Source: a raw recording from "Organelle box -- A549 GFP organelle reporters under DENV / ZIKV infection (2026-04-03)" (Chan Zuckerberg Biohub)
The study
Live A549 human lung adenocarcinoma cells, each well carrying one GFP-tagged organelle marker, were imaged in 3D every 6 hours on a spinning-disk confocal: two uninfected replicate wells, one with Dengue virus and one with Zika virus. Such a collection allows organelles to be compared with and without infection. Nobody chose this recording for what it shows, and it may be uneventful.

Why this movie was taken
It is one uninfected control field (well B1) among 35 listed for this marker: 18 uninfected, 8 Dengue, 9 Zika. Left panel: GFP-tagged LAMP1, a lysosome marker, as a maximum projection that may not span the whole cell depth, reduced in size and shown with gamma 0.7; the brightest parts can saturate. Right panel: label-free phase of the same field, one plane, reconstructed from brightfield. Both are grey. There are 4 frames, at 0, 6, 12 and 18 h after the first frame; 0.352 µm per pixel. No virus was added to this well. Contrast is fixed across the set; bleaching, drift and focus are uncorrected. Cells can move, divide or detach unseen between frames. Fields of one well may overlap and are not independent replicates.

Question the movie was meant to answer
In uninfected cells, how are the LAMP1 signal and the cells' shape and arrangement distributed, and do they change over 18 h?

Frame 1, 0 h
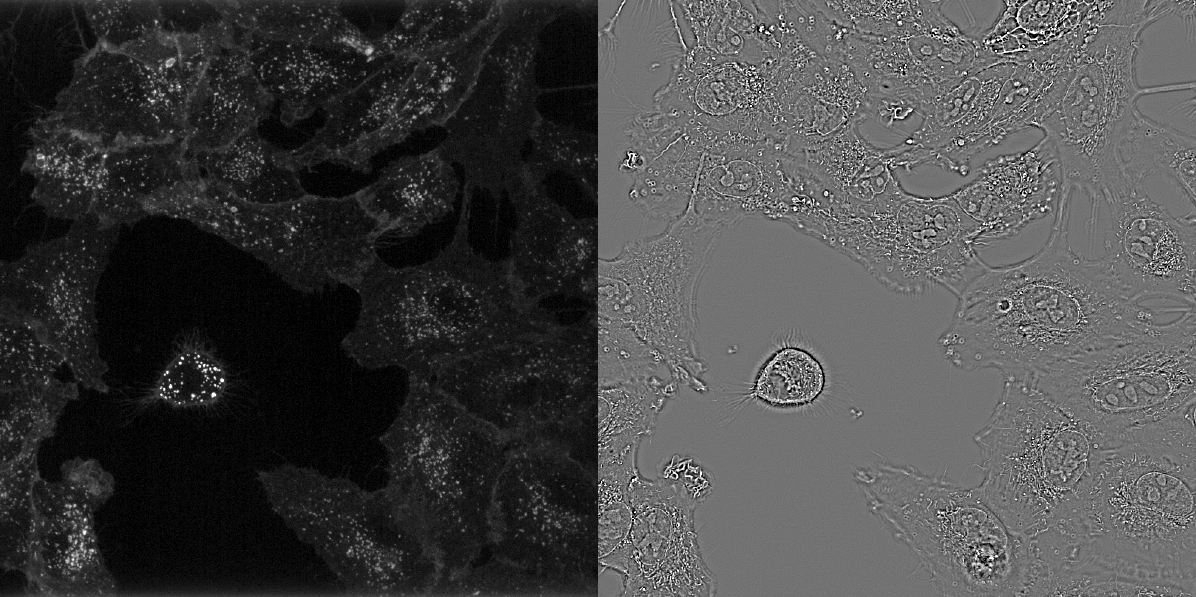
These A549 cells form a patchy, flattened epithelial sheet, and GFP-tagged LAMP1 shows where their degradative compartments lie. LAMP1 is a heavily glycosylated protein of the late endosome and lysosome membrane. It is known to reach lysosomes from the Golgi, largely by way of the cell surface (PMC13193097), while motors on microtubules move the organelles between the cell centre and edge. With no virus added, this field shows how lysosomes and cell arrangement vary on their own over 18 h.

Most spread cells now hold many separate LAMP1 puncta, densest around the nucleus and sparser in the thin outer cytoplasm, the usual layout in adherent cells. A few form rings, as expected where the membrane carries the marker around an unlabelled lumen in swollen endolysosomes. Fainter LAMP1 along cell margins and thin processes suggests a surface pool, perhaps increased by expression of the tagged protein. Marker level differs between neighbours.

The sheet borders a cell-free gap that runs out of view and that its members could spread into; one bordering cell already extends a folded lobe into it, lined with diffuse LAMP1 and probably ruffling. One isolated, rounded cell, about 25 µm across, sits in the gap, its large, bright LAMP1 bodies crowded around a dark centre, probably the nucleus or condensed chromosomes. Its fine radial fibres are probably retraction fibres, which cells are known to leave both when entering mitosis and when losing adhesion (PMC10165398). It may therefore be entering mitosis or stressed, less likely still attaching; rounding alone would concentrate its lysosomes in projection.

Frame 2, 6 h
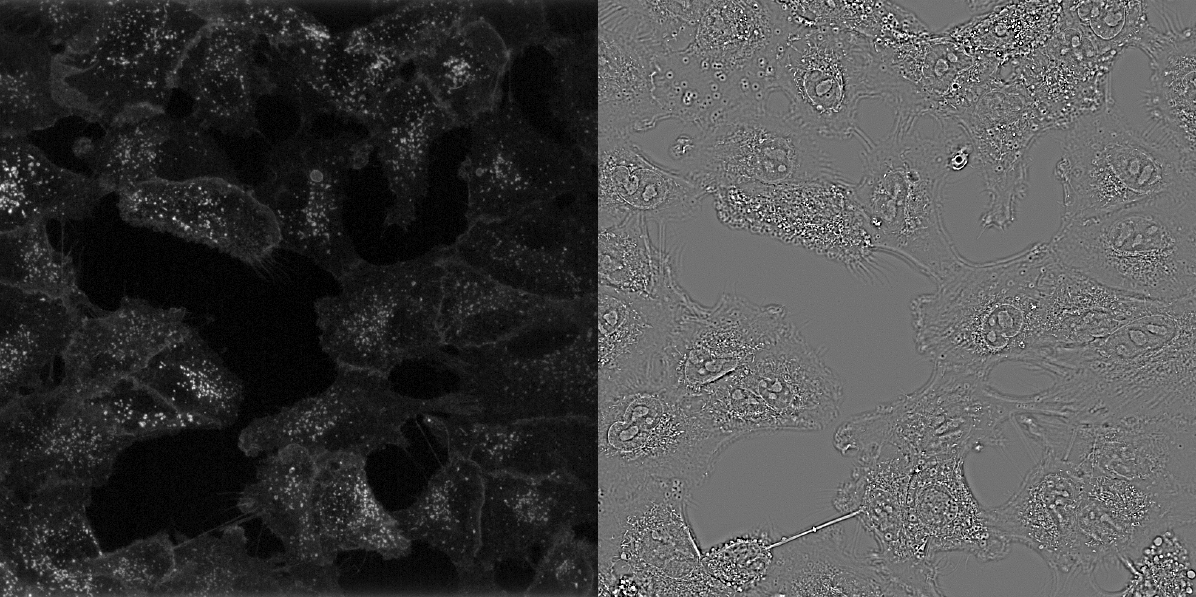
The sheet is closing its gap and rearranging at the same time. Cells have pushed into the original space from the left and below and now cover about half of it, while smaller openings have appeared between neighbours elsewhere. Cell-free area still falls overall, from about a fifth of the field to 10–15%. A549 cells are known to be motile and only loosely attached to each other, so crawling and spreading, with repeated making and breaking of contacts, probably accounts for this. One elongated, granular cell at the gap's upper edge trails fine fibres from one end, suggesting a retracting rear.

The isolated rounded cell is no longer there. Close to its former place, two flattened, adjoining cells carry LAMP1 bodies larger and brighter than most neighbours', separated by a membrane line. They could be its daughters, which would favour mitosis, but respreading, migration or detachment within the unseen six hours could also explain this. Bright, large lysosomes are not proof of descent, because an unrelated-looking cell farther left carries equally large and bright ones.

Elsewhere, lysosomes keep their separate, mostly perinuclear layout and uneven brightness between cells, so cell movement has not visibly disrupted their organisation.

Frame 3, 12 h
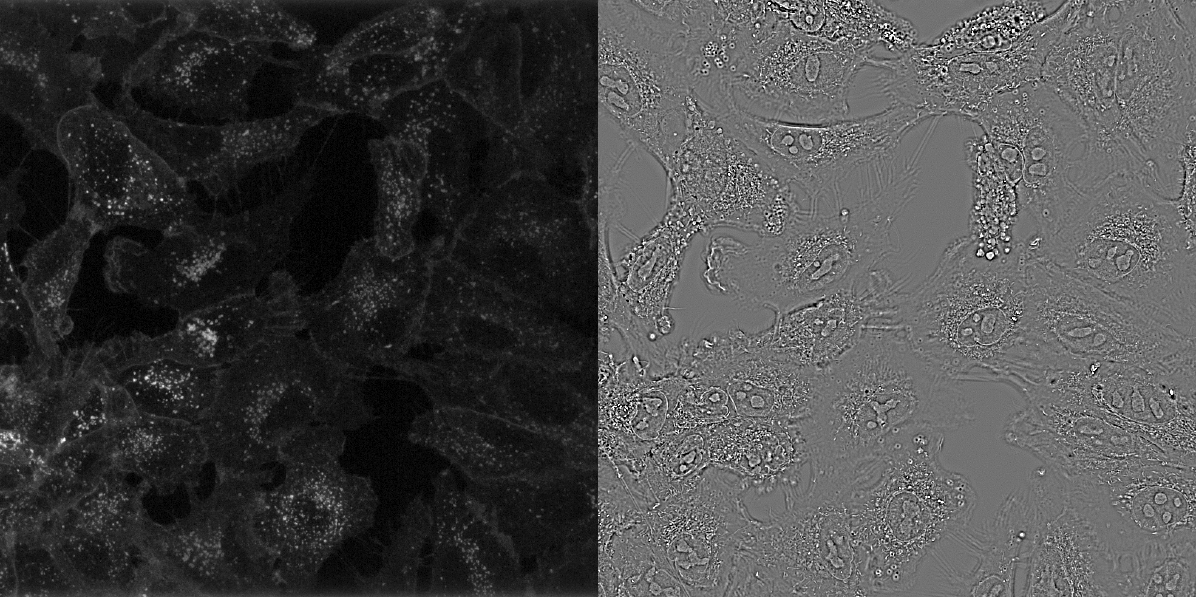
The cells have largely taken over the original gap, leaving less than a tenth of it open: broad, flattened cells now occupy its middle. Cell-free spaces have opened or shifted elsewhere, but they amount to only about 4–6% of the field, so the sheet is now clearly more confluent. Entry from several sides supports crawling and spreading rather than one advancing edge, though division could also have added cells. One cell within the former gap has a folded, LAMP1-outlined margin facing an open space, probably an actin-driven ruffle whose overlapping membrane concentrates the surface marker.

In that cell and a neighbour, lysosomes gather into compact clusters beside the nucleus, with a spread of about 5 µm against 8 µm in an ordinary cell nearby, leaving the outer cytoplasm almost empty. Elsewhere, dynein is known to draw lysosomes toward the microtubule-organising centre (PMC9452499), so a shift toward inward transport is plausible. Other cells keep dispersed puncta, so this is cell-to-cell variation, not a shared response.

Two dim-bodied cells with large, bright lysosomes farther left may be the earlier bright pair, now less closely joined, but six-hour gaps prevent confident tracking. Their relation to the rounded cell therefore remains unresolved.

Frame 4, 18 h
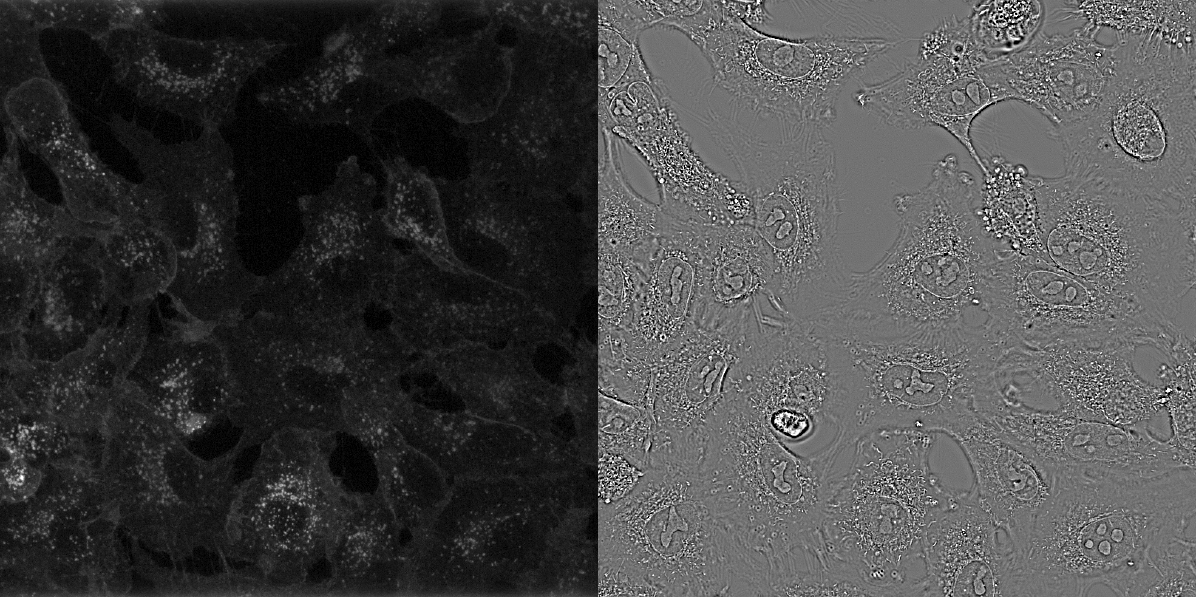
The sheet now trades one space for another: cells fill most of the opening on the left where the ruffled margin faced, while the central gap extends upward, where an elongated cell had bridged it. A thin process crosses this cell-free space to join two cells, probably a contact stretched as they pulled apart. Total open area hardly changes in these six hours, which fits continued crawling without further net closure.

Lysosomes of two cells in the former gap form crescents beside the nucleus. One is clearly looser than the tight clusters of 12 h, spreading over about 8 µm instead of 5 µm; the other is only slightly looser. If these are the same cells, the inward gathering was partly reversible, as expected when dynein and kinesin compete; cell exchange could also explain it.

A sharply refractile body about 13 by 10 µm, with diffuse LAMP1, now lies against one flattened cell. Its size suits a shrunken, dying cell or a large apoptotic fragment, attached or engulfed. In the upper right, a sharply outlined, granular oval lacks clear nucleoli. LAMP1 is brighter over it than around it, whereas most nuclei leave a dark hole, so it may be a compact, rounding cell body rather than a prophase nucleus. Another rounded, refractile cell has appeared at the upper limit of view and could be dividing or dying. Without virus, rounding, probable cell death and lysosome layout thus already vary between cells.

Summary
Uninfected A549 cells became more confluent while keeping their lysosomes mainly around the nucleus, where motors are known to pull the organelles along microtubules toward or away from the cell centre. At 0 h, spread cells held many separate LAMP1 puncta, mostly perinuclear, with fainter marker at margins and processes. One isolated rounded cell in a cell-free gap had large, bright LAMP1 bodies. By 6 h it was gone from that place, and two adjoining cells with bright lysosomes lay nearby. They may be its daughters, but no division was seen. By 12 h cells occupied over nine-tenths of the original gap, while smaller spaces opened elsewhere. Two cells there held compact lysosome clusters beside the nucleus, and one had a folded, probably ruffling margin. At 18 h crescents, one of them clearly looser, lay in that region, perhaps the same lysosomes partly redispersed. A refractile body, possibly a dying cell, rested against a flattened cell. Cell-free area fell from about a fifth of the field to 4–8%, nearly all of it by 12 h; after that, openings were traded without further net closure.

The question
The movie answers this partly. All four frames show LAMP1 mainly in separate perinuclear puncta, sparser toward cell edges, with weaker margin signal and clear differences between neighbours. This general layout persists, while compact clusters (12 h) and crescents (18 h) are local variations. Cells are mostly flattened, but shape, contacts and gaps change at every interval. The clearest change in arrangement is a gain in confluence between 0 and 12 h; cell cover also rose over 18 h in three other uninfected fields from both wells. Crawling, spreading and growth could all contribute. The brightest puncta lost about 40% of their contrast by 18 h, more than in three other uninfected fields (about 13–23%, one partly saturated), while the cells' overall LAMP1 level fell only about 10%. Fine detail also softened here, so focus and bleaching could cause this and marker abundance cannot be judged. Six-hour gaps prevent tracking individual cells, and one field cannot represent the well or show how infection differs.

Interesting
1. The rounded cell's LAMP1 bodies are strikingly large and bright (0 h), the largest partly saturated. Lysosomes may have fused or swollen under stress, or rounding may have stacked them in projection. Confidence is low; measuring volumes in the 3D stack, with DNA and viability dyes every few minutes, would separate these.

2. Some narrow cells are packed with phase-visible granules that appear to outnumber their LAMP1 puncta (6 and 12 h), though phase shows one plane and LAMP1 a projection. Lipid droplets or stress-related vesicles and surface blebs are likelier than lamellar bodies: in A549 cells, lamellar bodies were found after 21 days of specialised culture but not at 11 (PMC5085087). Culture age here is unknown. The granularity is clear but its identity is not; staining for neutral lipid and ABCA3 alongside LAMP1 would test it.

3. Lysosomes cluster tightly in two neighbours at 12 h, one bearing a folded margin. Clustering may accompany cell polarisation or local nutrient signalling, since nutrient withdrawal is known to draw lysosomes inward (PMC9452499). The clusters are clear, but the link to movement is a guess; fast imaging with a centrosome marker, then dynein inhibition, could test it.

